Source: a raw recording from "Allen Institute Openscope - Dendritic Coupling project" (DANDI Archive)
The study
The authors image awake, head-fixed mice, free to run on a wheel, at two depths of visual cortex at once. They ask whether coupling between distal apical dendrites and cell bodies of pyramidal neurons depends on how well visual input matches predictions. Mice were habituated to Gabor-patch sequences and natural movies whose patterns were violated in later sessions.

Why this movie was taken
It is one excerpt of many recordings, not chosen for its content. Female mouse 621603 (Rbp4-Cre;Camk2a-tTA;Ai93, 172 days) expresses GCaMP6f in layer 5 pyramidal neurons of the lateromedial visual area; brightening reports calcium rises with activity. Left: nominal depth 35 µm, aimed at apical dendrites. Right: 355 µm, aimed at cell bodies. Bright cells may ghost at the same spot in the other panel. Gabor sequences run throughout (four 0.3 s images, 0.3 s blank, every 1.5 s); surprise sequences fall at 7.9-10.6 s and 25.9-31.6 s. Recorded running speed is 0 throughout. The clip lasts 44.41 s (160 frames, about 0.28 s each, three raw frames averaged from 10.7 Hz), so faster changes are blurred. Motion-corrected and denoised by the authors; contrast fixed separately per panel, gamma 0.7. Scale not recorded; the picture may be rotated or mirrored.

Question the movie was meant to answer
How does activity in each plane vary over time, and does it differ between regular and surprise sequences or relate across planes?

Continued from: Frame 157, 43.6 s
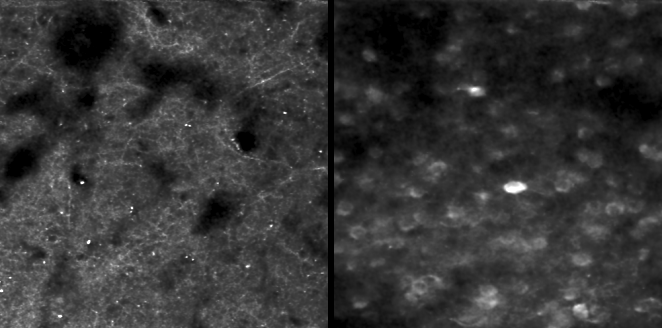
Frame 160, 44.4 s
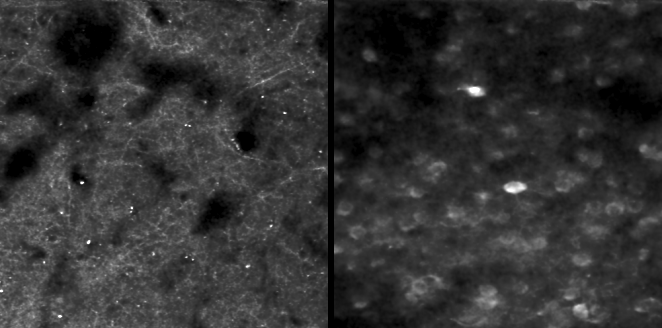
The compact layer 5 soma in the upper deep plane is still firing at the end of the clip. Its GCaMP6f signal climbs from 43.6 s, is strongest around 44.1 s and is only slightly lower at 44.4 s. A build-up over about half a second suggests repeated spiking that adds calcium faster than it is cleared. Its neurite stays lit with it, which again supports its being the cell's own dendrite. The very bright soma dims from saturation, while a hazy soma to one side of the compact cell fades by 43.9 s. The soma near the lower edge that fired at 9.5, 14.8 and 23.7 s brightens again at 43.9 s, as expected for a few spikes.

The tuft plane shows no branch-wide event during this sustained firing; a faint spot at the compact soma's own position is probably its ghost. Apart from one stretch, the scattered segments that accompanied the cell's previous burst do not return, weakening that pairing, although its tuft may lie out of plane.

Across the clip, sparse, staggered activity occurs in both planes during regular and surprise sequences, with no consistent surprise effect. The best-supported link across planes is between the 7.3 s branch group and the diffuse deep glow, which rose together repeatedly, but shared timing does not prove one cell.

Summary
Layer 5 pyramidal neurons carry tufts into layer 1, where dendritic and somatic spikes can each raise calcium. GCaMP6f showed mostly sparse, staggered bursts against a stable network. Somata fired singly or in small groups: the very bright cell by 1.7 s, a ring-shaped cell at 2.2 s, others in turn at 8.4-9.8 s, three together at 14.0 s, and several at 22.3-23.7 s. One soma and its wavy neurite rose together at 27.9, 29.3 and 29.9 s. A compact soma fired near 2.8 and 41.6 s and through the end.

Tuft branches were usually quiet, with brief events in distinct places: a lower group at 7.3-7.5 s, a curved process at 8.7 s, scattered segments at 23.7, 32.4 and 41.6 s, jagged segments at 24.0 and 34.4 s, and curved branches at 42.2 s. A long straight dendrite, separate from the lower group, fired at 10.6, 26.8, 31.6, 36.3 and 38.8 s.

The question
Partly. Activity over time is clear: both planes show sparse transients lasting from under a second to a few seconds. A surprise effect is not shown. Local rises were detected at about 1.9 per second during surprise and 1.3 during regular sequences in the deep plane, and 1.1 and 1.2 in the tuft plane. Sliding the surprise windows through the clip matched the deep-plane excess in about 14% of positions, so it may be chance. The straight dendrite fired in both surprise periods but also twice well after them.

Across planes, one grouping recurs: the lower tuft branches and a diffuse deep glow were lit together at 0.0 and 7.3 s, and some of those branches with the glow again at 13.1 and 34.4 s. Their correlation (0.78-0.86) exceeded every time-shifted comparison. Most other rises in one plane lacked a clear, repeated partner: somata at 2.2, 29.0 and 44.1 s, tuft events at 32.4 and 36.3 s. This is expected if planes contain different cells. In primary visual cortex about 40% of layer 5 somatic events also fade before the tuft (PMC6974354). Two surprise periods, saturation and averaging limit any test.

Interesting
1. The very bright soma stays filled throughout, yet its calcium signal repeatedly rises (1.7, 25.4, 27.4, 42.2 s). A soma matching it was still bright and responsive in a recording two days later. It may combine indicator in the nucleus with preserved firing. I am confident it responds, but unsure why it is bright; targeted electrophysiology and nuclear co-labelling could test this.

2. Just after surprise, at 32.4 s, at least eight segments across the tuft plane flashed together with no visible somatic partner. In other work large tuft events are usually shared across one cell's branches (PMC6974354), so this may be one tuft whose soma is out of plane. I am confident of the shared timing, but not its origin or any tie to surprise. Reconstructing single cells, with local NMDA-receptor block, could separate dendritic spikes from back-propagating bursts.

3. The lower branch group with its deep glow, and the curved branches with another glow (7.8 and 42.2 s), could each be one cell's tuft and out-of-focus soma. My confidence is moderate for the first and low for the second. Two days later the first glow's position brightened three times without those branches, though the superficial plane was a few micrometres shallower. Testing the full session, then tracing through a volume stack, would help.

